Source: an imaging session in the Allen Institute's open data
# Many VIP interneurons near the cortical surface come on when arousal fades

VIP interneurons are known as the cells that switch on when a mouse runs and its pupil widens. In the visual cortex of this mouse, only about half of them behaved that way. Another third, concentrated just under the surface, did the reverse. They were active when the animal sat still with a narrow pupil, and they lost more than half their activity within a second when it roused.

The contrast stood out because the mouse worked at a visual task for half an hour and then gave up while the pictures kept coming. The same cells could therefore be watched, under the same stimuli, over a wide range of arousal. Their combined activity was lowest in the middle of that range, where the mouse did most of its work.

## The circuit and the experiment

VIP cells are inhibitory neurons named for the vasoactive intestinal peptide they make. Other work has shown that they mainly inhibit somatostatin cells, which inhibit the dendrites of pyramidal neurons and inhibit VIP cells in return. Active VIP cells are therefore thought to release pyramidal neurons from inhibition. Only VIP cells were recorded here, so everything said about their partners is inference.

The mouse was a male of about six months whose VIP cells carried the calcium indicator GCaMP6f. Seven planes, 71 to 274 µm deep (roughly layers 1 to 3), were imaged about 11 times a second. They held 91 usable cells, 48 in primary visual cortex (V1) and 43 in the neighbouring lateromedial area (LM). Activity is given as ΔF/F, a cell's fractional brightening above its resting level. That level is an estimate, so ratios between small values are rough. Pupil diameter, the measure of arousal, is given relative to its median during the task.

A natural picture flashed for 250 ms every 750 ms, with grey in between, and the mouse earned water by licking when the picture changed. It had seen the same eight pictures in 54 earlier sessions. Occasionally a flash was left out, something it had met in only one earlier session. Five minutes of steady grey came before and after the hour of pictures, and a short repeated film closed the session.

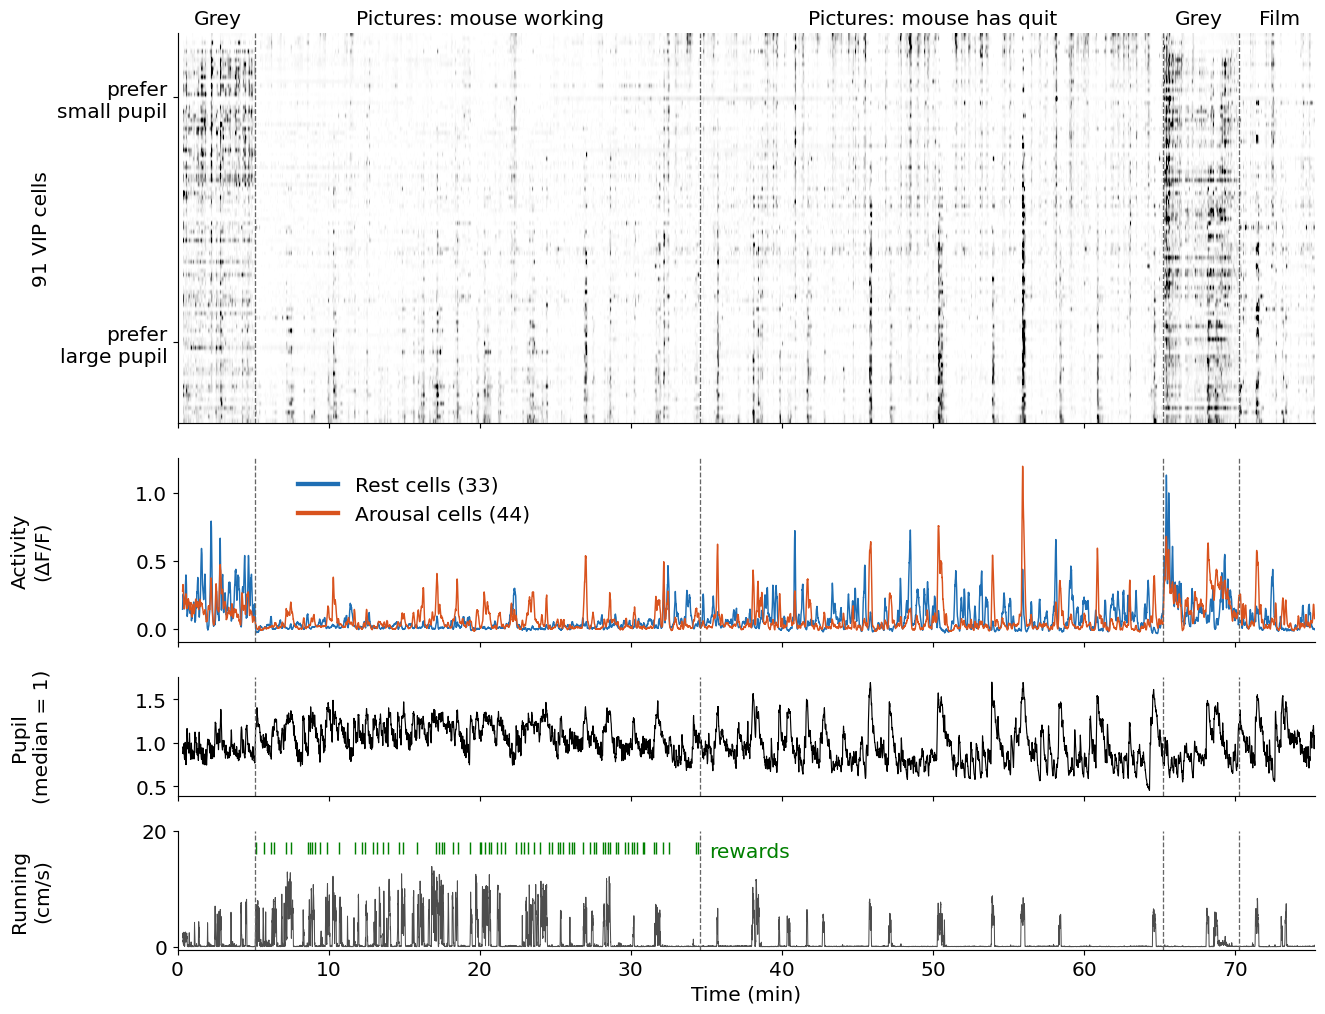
In the overview above, each row of the top panel is a cell and dark means active. For 29 minutes the mouse worked eagerly, catching 70 of 90 changes and often licking too early. It then caught none of the remaining 176. It mostly sat still with a narrow pupil, broken by short bouts of running in which the pupil opened very wide.

## 1. Arousal turns some VIP cells up and others down, depending on depth

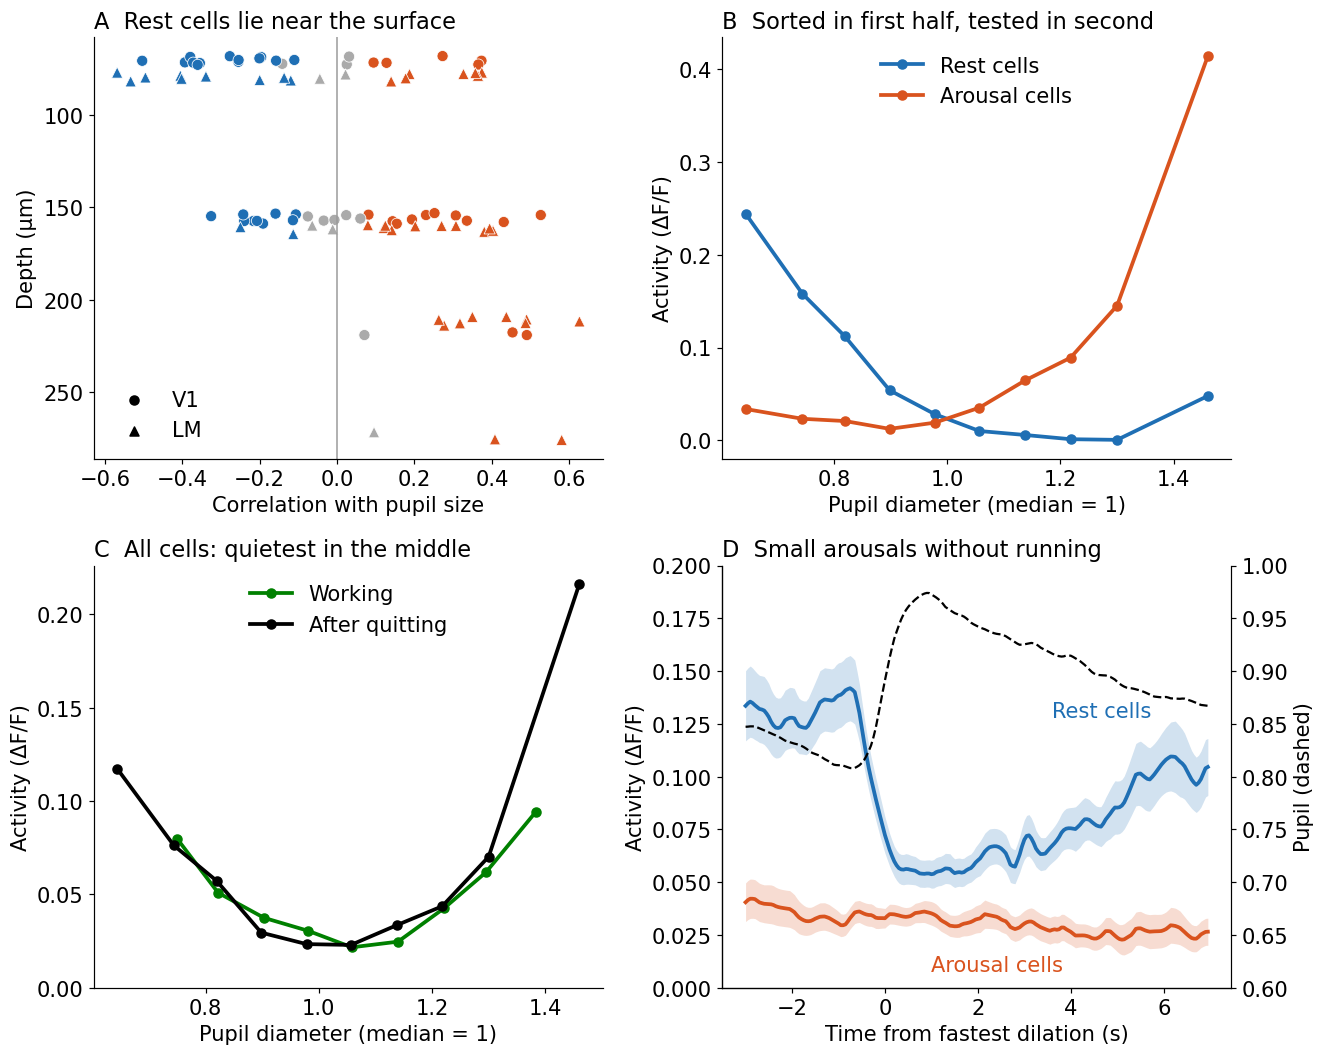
During the hour of pictures, 44 cells grew more active as the pupil widened and 33 grew less active, in each case beyond what chance alignment of slow signals would give. I call them arousal cells and rest cells. The names mark the two ends of a continuum, and 14 cells fell between. Running raised the arousal cells from 0.03 to 0.17 ΔF/F. It lowered the rest cells from 0.076 to 0.014.

Depth predicted which way a cell would go (panel A). Rest cells made up 22 of the 39 cells at 70–80 µm, in or just under layer 1. They were 11 of 38 at about 160 µm and none of the 14 below 200 µm. The gradient appeared separately in V1 and LM (rank correlations with depth of 0.42 and 0.58). The two kinds nevertheless mingled, and 12 of the shallowest cells were arousal cells.

Nearly every cell kept its preference. Of 27 cells identifiable as rest cells from the working half alone, 25 leaned the same way after the mouse quit, as did all 33 arousal cells identified that way (panel B). With only grey on the screen, 31 of the 33 rest cells still favoured a narrow pupil. During the pictures, all 33 did so even with running set aside. Arousal cells depended more on running, and without it their typical correlation with the pupil fell from 0.32 to 0.08.

Brain movement, gaze direction and the glow of surrounding tissue did not account for the pattern. The tissue drifted enough to change the resting brightness of a third of the cells, but the depth gradient was as strong in the stable ones.

There is a molecular precedent. Bugeon and colleagues (Nature, 2022) found that VIP cells in V1 were more active during running, except for one type, Vip-Reln, thought to lie in layer 1, which did the opposite. Across inhibitory types, those favouring rest expressed more inhibitory acetylcholine receptors. The rest cells here may include that type, with a rise in acetylcholine exciting one kind of VIP cell and silencing the other. That is a guess, since no genes were measured, and the rest cells at 160 µm lie well below layer 1.

## 2. The population is quietest where the mouse works

During the pictures, the two opposed slopes add up to a U (panel C). Mean activity was 0.088 ΔF/F when the pupil was below 0.8 of its median, 0.026 between 0.9 and 1.2, and 0.139 above 1.3. The U was partly present within single cells too, since 26 of them rose appreciably at both extremes.

The working mouse spent 57% of its time in the middle range and only 4% in the narrow range. After it quit, those shares were 34% and 30%. VIP cells were thus less active during work than afterwards, 0.040 against 0.067, even though the working mouse ran about three times as much.

Pupil size accounts for most of this gap. The curves from the two halves nearly coincide, and the curve from the idle half predicts a working average of 0.043, close to the one observed. They part above 1.3, where activity was 0.19 after quitting and 0.08 during work, partly because the late dilations were more extreme. The prediction is looser for each kind of cell alone and for estimated spiking, so engagement, satiety or time may have an effect of their own.

Mice are known to perform best at intermediate pupil sizes (Hulsey and colleagues, Cell Reports, 2024), but the session does not show that quiet VIP cells help perception. While this mouse worked, its success did not vary clearly with pupil size, and activity just before a change did not distinguish the 70 hits from the 20 misses.

## 3. Small arousals and rewards turn rest cells down

After quitting, the mouse roused briefly 120 times without running, and its pupil widened by about 16% of the median diameter. Rest cells fell from 0.130 to 0.058 ΔF/F within about a second and recovered over several seconds (panel D). Arousal cells as a group did not respond, staying at 0.036 before and 0.033 after. The two kinds therefore have different thresholds. The rest cells are unlikely to be silenced simply by the arousal cells recorded here, only three of which rose. A direct action of a neuromodulator, or the loss of some excitatory input peculiar to rest, would fit better.

Reward acted like one of these small arousals. It widened the pupil by about 10%, and over the next two seconds rest cells fell from 0.038 to 0.016 while the arousal cells' average held steady. Nineteen cells fell reliably, 14 of them rest cells. Only five rose, or ten if just the first second is counted. The whole population dipped by only 0.010, as it also did after missed changes, which brought no water. Unrewarded licking lowered the rest cells too, so their fall need not concern water at all.

This differs from mice learning an auditory task, in which reward or punishment activated about 80% of VIP cells in V1 (Szadai and colleagues, eLife, 2022). After 54 sessions, a reward may be too predictable to recruit them. The flashing pictures may also hold them down.

## 4. Each familiar picture sets its own level of suppression

As expected for familiar pictures (Garrett and colleagues, eLife, 2020), the cells were active out of step with the flashes. Eighty of the 91 climbed during the grey gap, and 69 fell once the picture appeared. Averaged over pictures, none rose in response to a repeated flash.

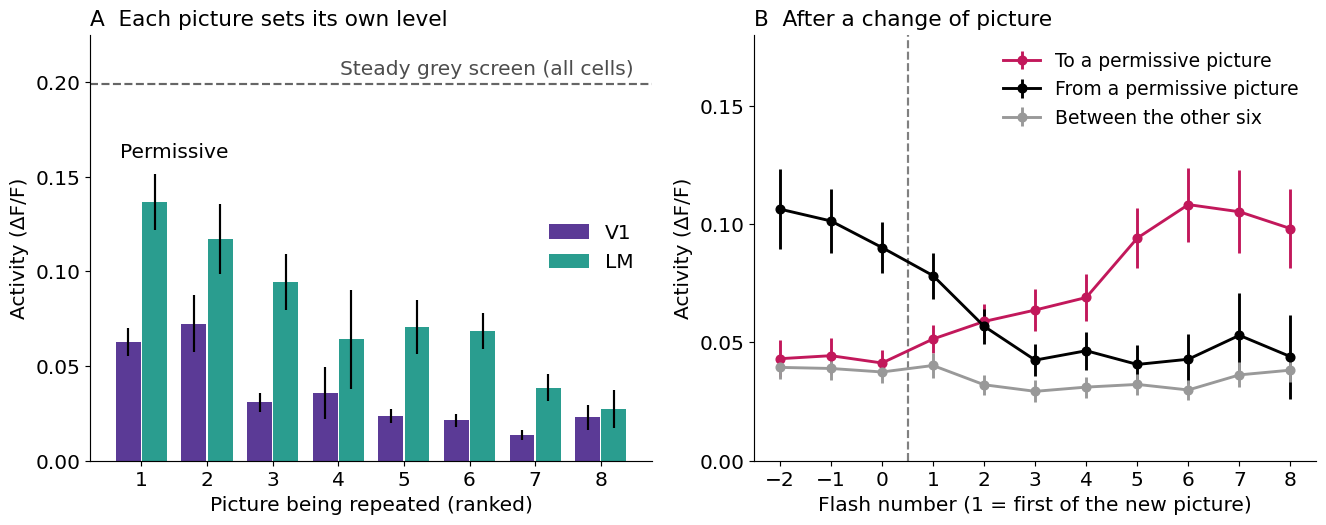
Less expected was how much it mattered which picture was being repeated. Mean activity ranged about fourfold, from 0.025 to 0.098 ΔF/F (panel A). Two pictures, which I call permissive, allowed the most activity, and they were the same two before and after the mouse quit. Even they held the population at about half its level on steady grey. Pupil size, running and licking did not differ among the pictures.

The cells largely agreed with one another. Of 67 cells whose activity depended on the picture, 56 were most active under one of the permissive two. V1 and LM ordered the pictures similarly (correlation 0.85), although V1 cells were only half as active. Rest cells and arousal cells agreed as well (also 0.85). The pattern of activity across cells over one flash and gap identified the picture on 44% of held-out occasions, against a chance rate of 12.5%.

Cells with opposite responses to arousal thus share one visual influence. The probable source is inhibition pooled from the local network, with each picture driving somatostatin cells to a different degree. VIP and somatostatin cells are known to have complementary preferences for contrast, with VIP cells favouring weak stimuli (Millman and colleagues, eLife, 2020). The permissive pictures may simply be the weakest ones for this patch of cortex. The pictures were not available to check this, and some weak excitation by the permissive pair cannot be excluded.

## 5. Suppression takes seconds to lift after a change of picture

When the picture changed, the cells did not jump to the new level (panel B). After 58 switches to a permissive picture, leaving out one that fell in a large burst during running, activity went from 0.045 to only 0.057 over the first three flashes. It reached 0.103 on flashes five to seven, three to five seconds after the change. The delay remained after allowing for pupil, running and licking. It was statistically clear during work, but less so after quitting and in the noisier estimates of spiking.

The fall looked quicker. After 58 switches in the other direction, activity dropped from 0.100 to 0.059 over the first three flashes and then to 0.044. Those flashes thus delivered 21% of the eventual rise but 72% of the eventual fall. The indicator does not readily explain this, because calcium signals rise fast and decay slowly. However, switches among the other six pictures also gave a slight dip. Allowing for it narrows the contrast to 27% against 53%, which is within the noise.

One likely mechanism is adaptation. Any newly presented picture may drive the network strongly enough to suppress VIP cells, with a permissive picture losing its grip only after several repeats. Alternatively, inhibition left by the previous picture may take seconds to clear. Either way, a VIP cell's activity reflects the last few seconds of vision as well as the present flash.

## 6. A blank screen releases nearly all the cells

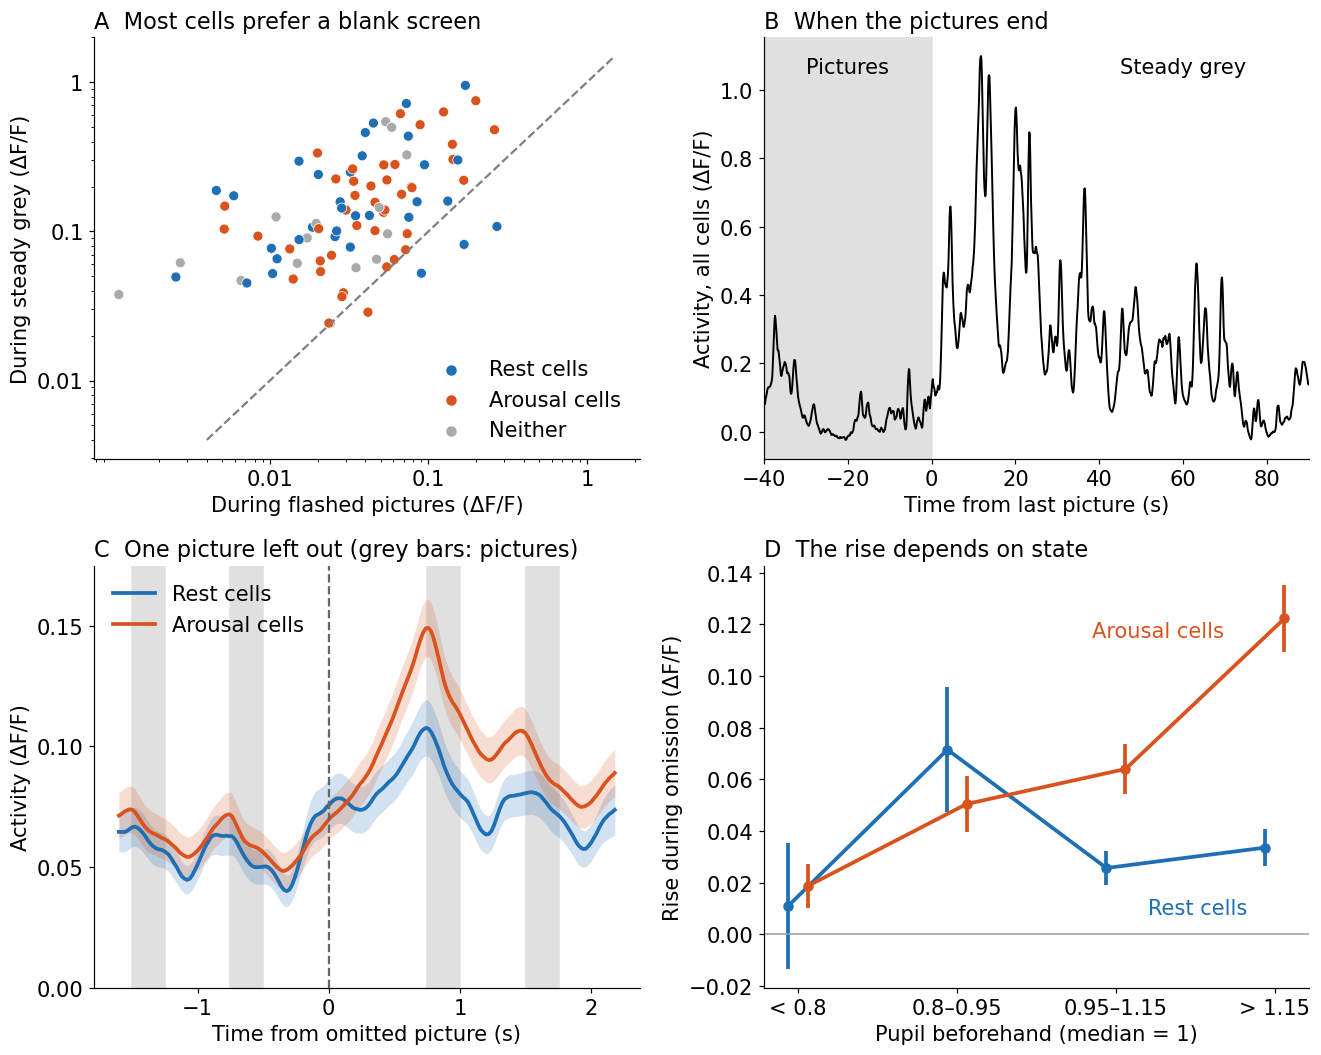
Steady grey was the condition in which these cells were most active. Eighty-seven of the 91 were more active on grey than during the pictures, and the population averaged 0.199 against 0.054 ΔF/F (panel A). With the mouse still and its pupil of middling size, the two grey periods gave 0.17 and 0.21, against 0.029 during pictures. The difference appeared at both ends of the session, which argues against drift. The film pushed activity back down to 0.061, so suppression does not require flashing.

When the pictures ended, activity overshot (panel B). From 10 to 30 seconds after the last flash it averaged 0.53, higher than in any 20 seconds of the preceding hour, while the mouse sat still with a narrow pupil. It subsided over about a minute. This looks like a rebound from long inhibition, but it could be observed only once.

Activity on grey kept much of the organisation it had during pictures. Pairs of cells that fluctuated together in one condition tended to do so in the other (similarity 0.58, against less than 0.1 with cell identities shuffled). The V1 and LM populations rose and fell together on grey, with a correlation of 0.69, which suggests input shared across areas.

The U, however, all but disappeared. On grey, both kinds of cell stayed active at middling pupil sizes, and the population averaged 0.21, 0.17 and 0.23 in the narrow, middle and wide ranges. The U returned during the film (0.09, 0.03 and 0.16). Visual suppression may create it by leaving each cell active only in its most favourable state.

Three of the four cells that preferred pictures to grey were alike. They lay in the shallowest LM plane, were among the strongest rest cells, and were about twice as active during pictures as on grey. They hint that rest cells are themselves of more than one kind.

## 7. The response to a missing picture depends on state

When a flash was omitted, 74 of the 91 cells kept climbing until the next picture cut them off, 0.75 seconds later (panel C). The mean rise over 181 omissions was 0.053 ΔF/F. This ramp is well known in VIP cells. Here it occurred in 41 of 44 arousal cells and 22 of 33 rest cells. The only cell that reliably fell was one of the three picture-preferring rest cells.

The same omission had very different effects at different moments (panel D). In arousal cells the rise grew sixfold, from 0.019 after a narrow pupil to 0.122 after a wide one. A wide pupil usually meant running, but the rise still reached 0.07 without it. Rest cells showed no such steady trend. The ramp did not require the task: it was 0.066 during work and still 0.044 after quitting.

The preceding picture also left a trace. Activity at the end of an omission reached 0.175 after a permissive picture and 0.096 after the others. Earlier analyses of this task found no information about the preceding picture in VIP omission responses (as summarised by Najafi and colleagues, iScience, 2025). The disagreement is modest, because much of the difference here was present before the omission, and the rise itself did not differ reliably.

Is the ramp a signal of surprise, or just the start of the response to a blank screen? Several observations fit the plainer reading. It continued a climb already under way in every gap. Its peak, 0.13, stayed below the ordinary level on steady grey, and omissions produced no sustained widening of the pupil. Cells with larger ramps were the more active ones on grey (rank correlation 0.59), though partly because some cells give larger signals in every condition.

One observation leaves room for expectation. The rise grew from 0.035 in the first ten minutes of work to 0.084 in the remainder, in an animal for which omissions were still fairly new. But background activity rose by two-thirds over the same period, so a slow weakening of suppression could explain this as well. Nor did the growth last, since the rise shrank after quitting to 0.023 in the final ten minutes. With only one flash rhythm, the two accounts cannot be fully separated.

## What the session suggests about the circuit

In this one mouse, two influences governed VIP cells. Vision pushed nearly all of them down, by an amount that depended on the picture and on the preceding seconds. Arousal pushed them in opposite directions, with the cells that favoured rest commonest near the surface. An average over all VIP cells would hide this opposition, since similar totals came from largely different cells in the resting and the running animal.

What the rest cells do to the cortex is unknown. If they inhibit somatostatin cells, as other VIP cells do, then pyramidal dendrites may be released from inhibition at both extremes of arousal, by different cells. If they have other targets, their activity may not be disinhibitory at all. Telling these apart would require recording their partners and identifying their molecular type.

